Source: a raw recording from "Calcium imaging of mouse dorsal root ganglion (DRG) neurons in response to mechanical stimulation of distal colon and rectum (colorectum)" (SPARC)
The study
The authors remove mouse colorectum with its spinal nerves and attached ganglia, keep them alive in Krebs solution at 32-34°C, stimulate the colorectum mechanically and then chemically, and record which DRG neurons respond and in which ganglia.

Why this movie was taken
It is one of many recordings, made to map colorectal sensory neurons across thoracolumbar and lumbosacral ganglia; it was not picked for its content and may be uneventful. It shows the T12 ganglion of mouse 20200930 (saline group). The file name indicates graded colorectal distension (steps from 15 to 60 mmHg); onset times are not recorded. VGLUT2 sensory neurons express GCaMP6f (brighter when calcium rises); widefield. Only a small share of a ganglion's neurons serve the colon. Left: fluorescence as deposited, reduced in size. Right: same field, aligned, each spot's rise over baseline relative to its surroundings (black none, white 5%), lightly smoothed; it hides field-wide changes, and movement, focus shifts, debris or dust can light it up. 175 frames, one in 7 of 1225, so brief events can be missed. No time stamps (complete recordings in the series last about 30-35 s); scale not recorded.

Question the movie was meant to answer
Do any neurons in this ganglion change calcium during the colorectal distension recording, and if so where and when?

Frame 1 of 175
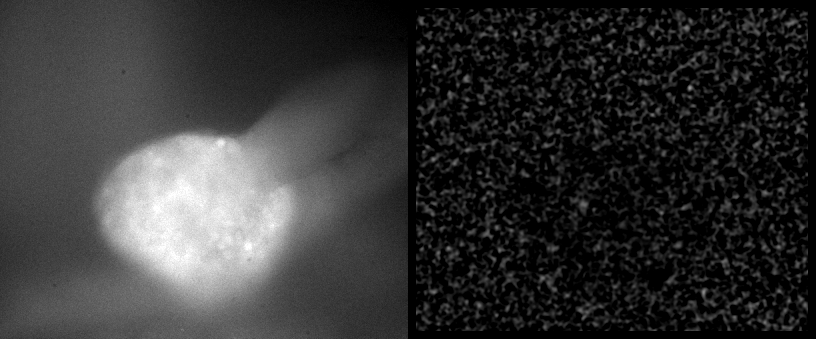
The T12 dorsal root ganglion houses the cell bodies of sensory neurons, whose peripheral axons run out to skin, muscle and viscera while their central branches enter the spinal cord. It appears here as a compact, bright body with paler bands, probably nerve or root, leaving one side. A thoracolumbar ganglion such as this supplies the colorectum through the splanchnic nerves, but only a few of its neurons do so. Distension stretches the gut wall and opens mechanically gated channels in their endings. The resulting spikes travel to the ganglion, where spikes that invade the soma open voltage-gated calcium channels, and GCaMP6f brightens as calcium rises. Stepped pressure should recruit low-threshold afferents first and high-threshold ones, many probably nociceptors, later.

At present the ganglion looks to be at rest. Its diffuse glow is baseline GCaMP6f from many VGLUT2 neurons stacked in depth, with some rounded somata resolved near the side where the bands leave. The few brightest spots could be cells with more indicator, higher resting calcium or poor health; brightness alone does not show firing. Relative to baseline, the ganglion shows only noise like that outside it, apart from one faint, soft patch near its middle, too weak to call a neuronal response from a single frame.

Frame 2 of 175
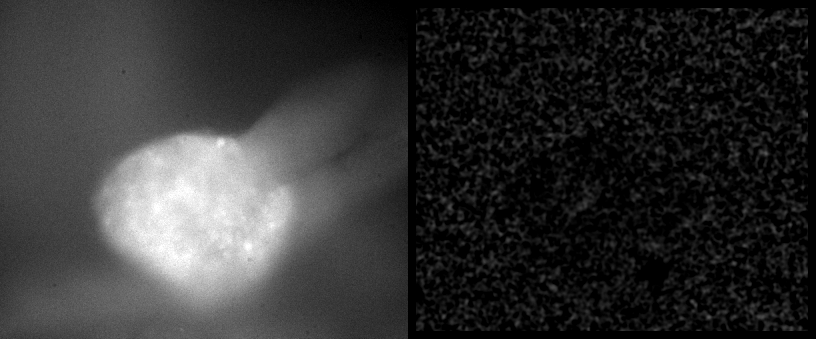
The ganglion shows no new calcium rise over this interval, which is probably about 0.2 s if this recording is as long as others in the series. GCaMP6f brightens within tens to hundreds of milliseconds once spikes invade a soma, so a strong burst in a well-focused cell should already stand out as a compact, cell-sized spot. None appears, and the relative signal inside the ganglion is no stronger than outside it. Either the colon is not yet being distended enough to excite T12 afferents, or any active cells are too few, too deep or too weakly driven to detect.

The soft patch near the ganglion's middle is still faintly present, diffuse and no brighter, so no neuron is starting to respond there. It could be noise or out-of-focus tissue, but a neuron whose calcium was already falling after firing before the recording would look much the same; only its later course can help.

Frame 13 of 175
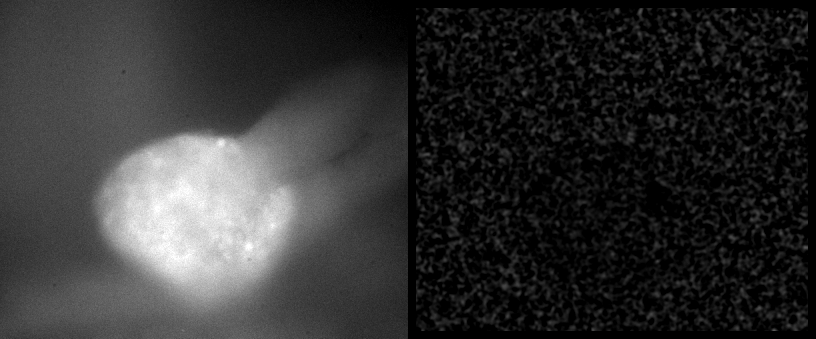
The T12 neurons show no new calcium rise for roughly another 2 s, if this recording is as long as others in the series. No soma brightens and stays bright. The soft patch near the middle fades over this time without sharpening into a cell. Calcium left over from firing before the recording would fade like this, and a neuron at about the same place is active in another recording of this ganglion, so a deep neuron is possible; the signal is too weak to be sure.

The whole ganglion shifts by a few percent of a soma's width about 1.2-1.6 s in, while dust on the optics stays put. Three other distension recordings in the series shift at nearly the same moment and a mucosal-shear recording does not, so the first pressure step has probably begun, tugging the ganglion through its nerve or moving the bath. If so, its first second recruits no detectable T12 afferent.

A small dim area also moves across the nerve-side part of the ganglion toward where the nerve or root leaves. A calcium fall would stay in its own soma, so this is probably particulate drifting in the bath and shading the tissue.

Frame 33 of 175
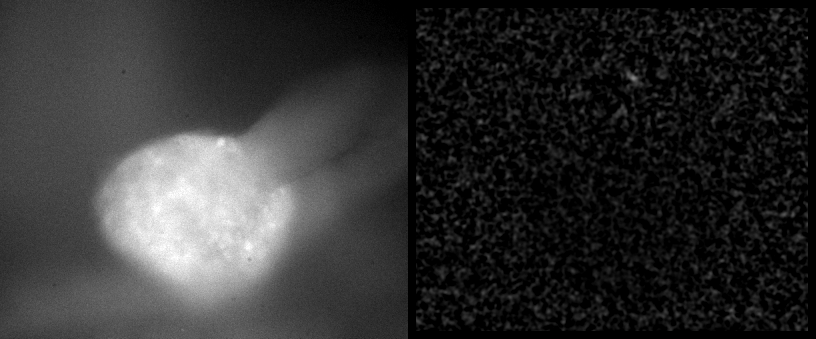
The first pressure step probably ends in this interval without recruiting a detectable T12 afferent. The ganglion shifts back just before the current frame, some 24-25 frames (about 4-5 s) after its first shift, as it does in other distension recordings in the series. The interval fits the 5-s steps used in an earlier study with this kind of preparation [PMC6513768]. Over these 3.5-4 s no soma shows a compact, fixed rise, and the ganglion's relative signal stays at noise level, although weak or very brief firing could still be missed. The pressure itself is not recorded; if the steps ascend, this was 15 mmHg.

The one signal that stands out lies beyond the ganglion's margin, beside the nerve or root, and moves steadily away into the bath. A neuron's calcium rise would stay within its own cell body, so this is not a response. It continues the path of the earlier dim area, which supports the drifting-particulate reading: probably the same material, shading the bright ganglion but scattering light or glowing weakly against the dark bath. A faint streakiness along the nerve comes with the shift, so it is better explained by movement than by axonal calcium.

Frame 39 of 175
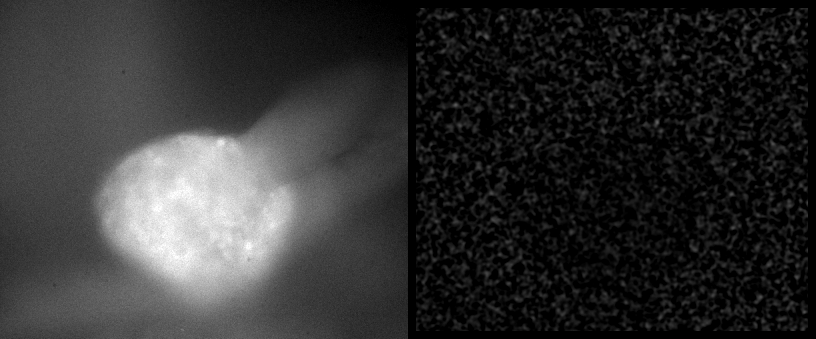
The T12 neurons stay at resting calcium for about another second, if the recording is of typical length, in what is probably the pause between the first and second pressure steps. The ganglion keeps the position it took when the first step ended. No soma rises above noise or holds a fixed signal, and the somata near the nerve side keep their resting glow, so there is no sign of a delayed discharge after the step. The relative noise is lower over the bright ganglion than over the dark bath, so a sustained, well-focused response of a few percent should be visible; weaker, deeper or briefer firing could still escape.

The spot in the bath shifts slightly farther from the ganglion, weakens and is lost by the current frame, as expected of a particle leaving focus or dispersing. The faint streakiness along the nerve has also gone, so it gives no support for axonal calcium.

About 7-8 s in, no afferent is detectably recruited. The lowest pressure, if that came first, may be below threshold, or this ganglion may have no responsive colonic neurons in focus.

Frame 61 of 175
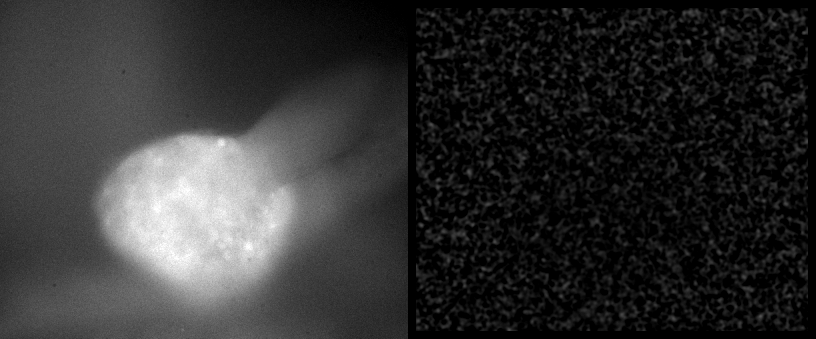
The second pressure step probably begins at the start of this interval, again without recruiting a detectable T12 afferent. The ganglion makes the same small shift as before at about 7-8 s and holds it to the current frame, at about 10-12 s if the recording is of typical length. No soma gains a compact signal that persists from one moment to the next; the faint flecks change position each time and are strongest over the dark bath, as expected of noise.

One soma, in the part of the ganglion farthest from the nerve or root, gains about half a percent on its surroundings, detectable only by averaging many frames. Its own fluorescence does not rise; the tissue around it dims slightly more. Less bleaching, a minute shift or a very slow calcium gain could do this, so it is not yet a response.

In DRG somata studied this way, GCaMP6f takes 1-2 s to return to baseline after firing [PMC6513768], so sustained firing in a well-focused afferent should not have slipped between samples; a few isolated spikes in a deep cell could have. A neuron already firing steadily from the start could also be missed, because its calcium would be part of the baseline.

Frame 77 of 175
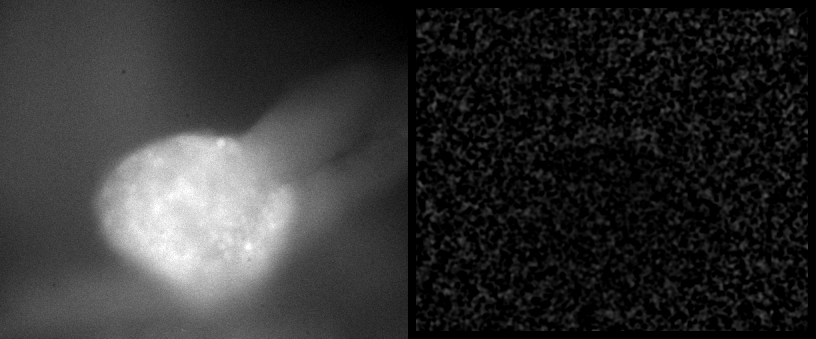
The second pressure step probably ends and the third begins in this interval, and still no T12 afferent is detectably recruited. The ganglion shifts back about 0.7 s after the previous frame, stays there for 8 frames (about 1.5 s), then shifts again about 0.8 s before the current frame, at roughly 13-15 s if the recording is of typical length. That repeats the pattern of the first two steps and the timing seen in other distension recordings in the series, which makes a tug through the attached nerve, or a pulse in the bath, the likely cause.

No soma gains a compact signal that persists, and the resolved cells near the nerve side keep their resting glow. A faint band in the current frame, along the ganglion's margin beside the nerve or root, is what such a small shift of a bright edge would give; activated neurons would appear as separate, rounded spots. The soma far from the nerve that had gained slightly on its surroundings holds that small gain without brightening in its own right.

If the steps ascend, 15 and 30 mmHg have now passed without a visible response in this focal plane.

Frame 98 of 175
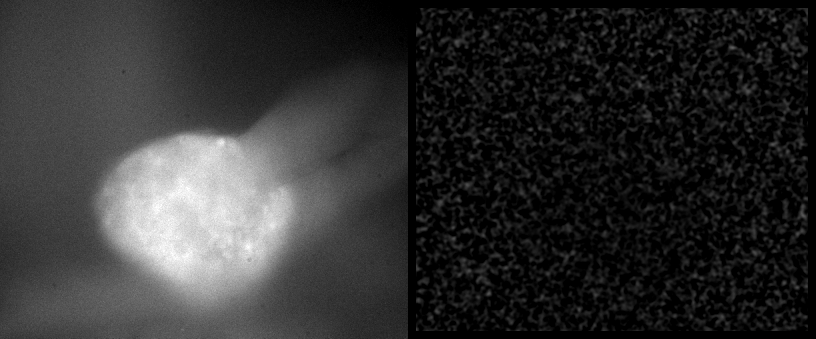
The third pressure step probably runs through nearly all of this interval and ends just before the current frame, at about 17-20 s if the recording is of typical length; the ganglion shifts back at that point, as after the first two. No T12 neuron responds to it detectably. A soma-sized rise of 1.5% held through the step would have stood clear of the noise, and none does; deeper, weaker or isolated firing could still be missed. The faint band along the margin does not persist.

The one odd cell is the soma far from the nerve or root. It keeps gaining slowly on its surroundings and is now nearly 1% above its early level, about twice as much as anywhere else inside the ganglion, and a trace of it shows at moments in the relative signal. Its own fluorescence is still flat while the surrounding tissue dims, so bleaching differences or slow focus drift remain as likely as a calcium rise. It does not rise and fall with the steps, as an afferent driven directly by stretch should.

If the steps ascend, 15, 30 and 45 mmHg have now passed, and only a high-threshold afferent would remain to be recruited.

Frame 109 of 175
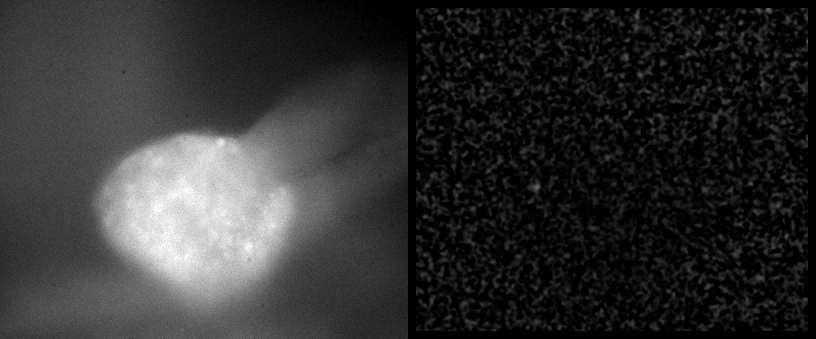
One T12 neuron is now probably raising its calcium. The soma that had been gaining slowly on its surroundings, far from the nerve or root, begins to brighten in its own right, by somewhat under 1%, and becomes a compact spot that holds its place to the current frame, at roughly 19-22 s if the recording is of typical length. This is a quickening of a slow climb, not an abrupt onset.

The fourth pressure step probably begins within the same interval: the ganglion shifts back about 1.2-1.5 s after the previous frame and again about 0.7-1 s before the current one. The climb steepens around that second shift, which would fit a high-threshold afferent if this is 60 mmHg. But the soma was already brightening slightly before it, and movement may contribute a little. Earlier shifts of the same size raised no such spot, so movement alone is an unlikely cause.

Spikes invading the soma and opening voltage-gated calcium channels are one explanation. In a similar preparation single spikes gave transients above 3% [PMC6513768]; here none stands out, so the cell may be deep and firing weakly, or its calcium may be creeping up without spikes. No other soma joins it.

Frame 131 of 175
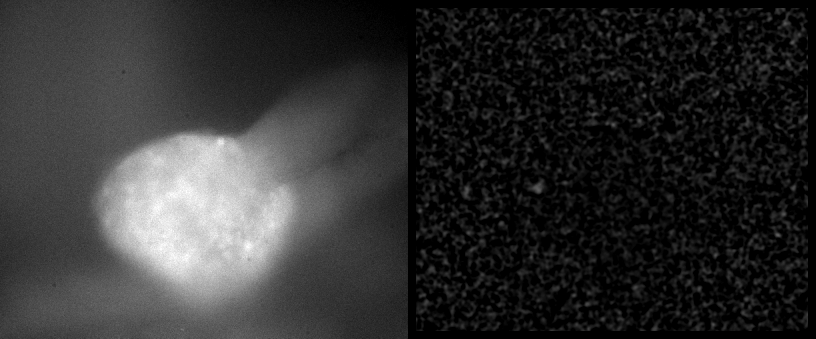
The T12 neuron far from the nerve or root keeps its raised signal and climbs slightly further through what is probably the fourth pressure step. By the current frame, about 22-26 s in if the recording is of typical length, it is about 1% brighter than before the rise while the tissue around it has dimmed a little. It fluctuates from frame to frame, but no more than other parts of the ganglion, so there is no evidence of a pause or of separate bursts.

Noise would not keep choosing one soma-sized site, and drifting material would move on. In DRG somata GCaMP6f returns to baseline within 1-2 s of firing [PMC6513768], so a signal held for some 4 s requires either repeated spiking or calcium raised by another route. Tonic firing of a slowly adapting, high-threshold colonic afferent held under stretch would give a plateau during the step; so would ongoing spontaneous firing or a slow calcium gain in an ailing cell.

The ganglion shifts once more at about the previous frame-but-one, probably as the step ends, so the next seconds test whether the signal depends on stretch. No second soma joins it; the faint spot in the current frame lies outside the ganglion.

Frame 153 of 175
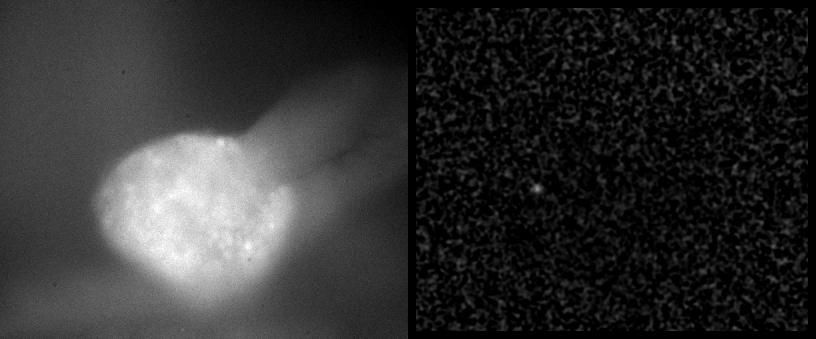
The single T12 neuron keeps its raised calcium after the fourth pressure step has probably ended, which weakens the case that stretch is driving it. Its signal stays in the same place and still edges upward over these 4 s, reaching the current frame at about 26-31 s if the recording is of typical length. In DRG somata GCaMP6f returns to baseline within 1-2 s of firing [PMC6513768], so an afferent that fired only while the colon was stretched should have dimmed by now.

Continued firing after the stimulus, spontaneous firing, or a slow calcium rise without spikes would all fit. The smooth climb, with no transient larger than the noise, favours a slow process or weak tonic firing in a deep cell; it gives no sign of firing becoming faster. Slow focus drift may add to it, since the ganglion's margin on that side brightens slightly as well, but no other soma inside the ganglion changes nearly as much, so drift is unlikely to explain it all.

The ganglion makes no further abrupt shift, which fits the end of the pressure series. No second neuron is detectably recruited.

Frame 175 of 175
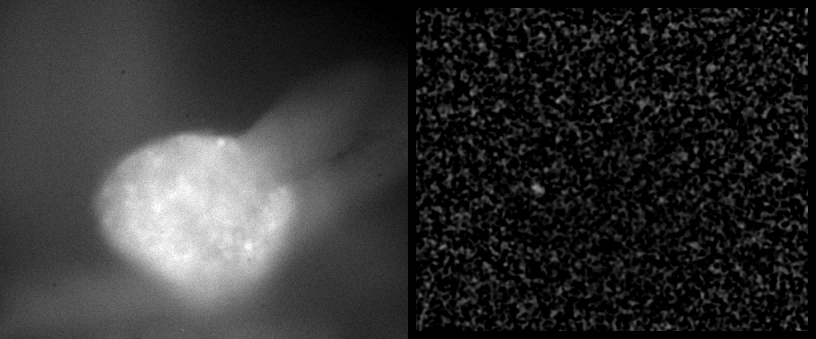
The first T12 neuron keeps its raised signal to the end, about 30-35 s if the recording is of typical length, and a second neuron beside it probably fires. The first cell ends roughly 3% above its early level relative to its surroundings, though only a little over 1% in its own fluorescence. It does not decay in the 8-9 s since the last pressure step probably ended, so stretch alone does not explain it; spontaneous firing or slow calcium gain in an unhealthy cell fits better.

The second signal lies about two soma widths away, toward the nerve. It appears weakly, then rises clearly to about 1.5% for less than a second, fades, and weakly reappears at the very end. This faster rise and fall fits calcium after short bursts of spikes. A neuron at the same place also fires in another recording of this ganglion, late in the second step and again during the fourth, falling soon after that one ends. It is therefore the better candidate for a colonic afferent, but its firing here comes some 6-8 s after the last step, so it may be spontaneous or driven by later movement of the gut.

The current frame is noisier everywhere, so its scattered flecks are not recruitment.

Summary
T12 sensory neurons carry signals from skin, muscle and viscera to the spinal cord, and a few serve the colorectum. Stretch opens mechanically gated channels in colonic endings. When the resulting spikes invade the soma, calcium enters and GCaMP6f brightens. Times assume a typical 30-35 s recording.

The ganglion itself probably reveals the stimulus. It makes small, abrupt shifts that mark four holds of 24-25 frames (about 4-5 s): frames 8-31, 40-64, 73-96 and 105-129. Three other distension recordings share this timing closely and a mucosal-shear recording does not. It fits the 5-s steps of earlier work [PMC6513768].

No neuron rose and fell with these holds. One soma far from the nerve gained slowly on its surroundings from about frame 40, brightened in its own right from about frame 98-105, and stayed raised to the end, with no decay after the fourth hold. A second soma close by rose weakly at frames 162-165, clearly at 167-170 and weakly again at 174. A drifting signal beside the nerve (frames 21-37) was probably particulate.

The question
Partly answered. One T12 neuron, in the part of the ganglion farthest from the nerve or root, probably raised its calcium from about frame 98-105 to frame 175. It ended roughly 3% above its early level relative to its surroundings, but only a little over 1% in its own fluorescence. Its fixed, soma-sized place argues against noise and drifting material, and its slow course through the shifts argues against movement; slow focus drift or an unhealthy cell remains possible. A second neuron, about two soma widths toward the nerve, very probably fired near frame 168.

Neither follows the distension. The first began its climb before the fourth hold and did not fall after it; the second fired some 6-8 s after the last hold. Pressure was not recorded, so the hold times are inferred from movement and their order is assumed. A 1.5% rise held through a step should have been seen; weaker, deeper, very brief or already steady activity could have been missed.

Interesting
1. The main neuron climbs for many seconds without visible transients, although GCaMP6f in DRG somata gives more than 3% per spike and recovers within 1-2 s [PMC6513768]. Weak tonic firing in a deep cell, or calcium creeping up without spikes, would look like this. Its climb does quicken near the start of the fourth hold, so a high-threshold response that outlasts the stimulus is not excluded. I am confident of the time course, not of its cause. Full-rate traces, repeated steps and a recording without distension would separate these.

2. The second neuron lies where a cell in the companion recording of this ganglion (20200930_T12_Lyr1_distend) is active late in the second hold and during the fourth. It is probably the same neuron, and may be a colonic afferent that also fires without distension, perhaps when the gut contracts. Confidence is moderate that it is a real neuron and low that it is colonic. A retrograde tracer from the colon and a record of colonic movement would test this.

3. A soft patch near the ganglion's middle fades over the first 2 s, at about the place of another neuron active in the companion recording. It could be calcium falling after firing that preceded the recording. Confidence is low; a longer baseline would test it.

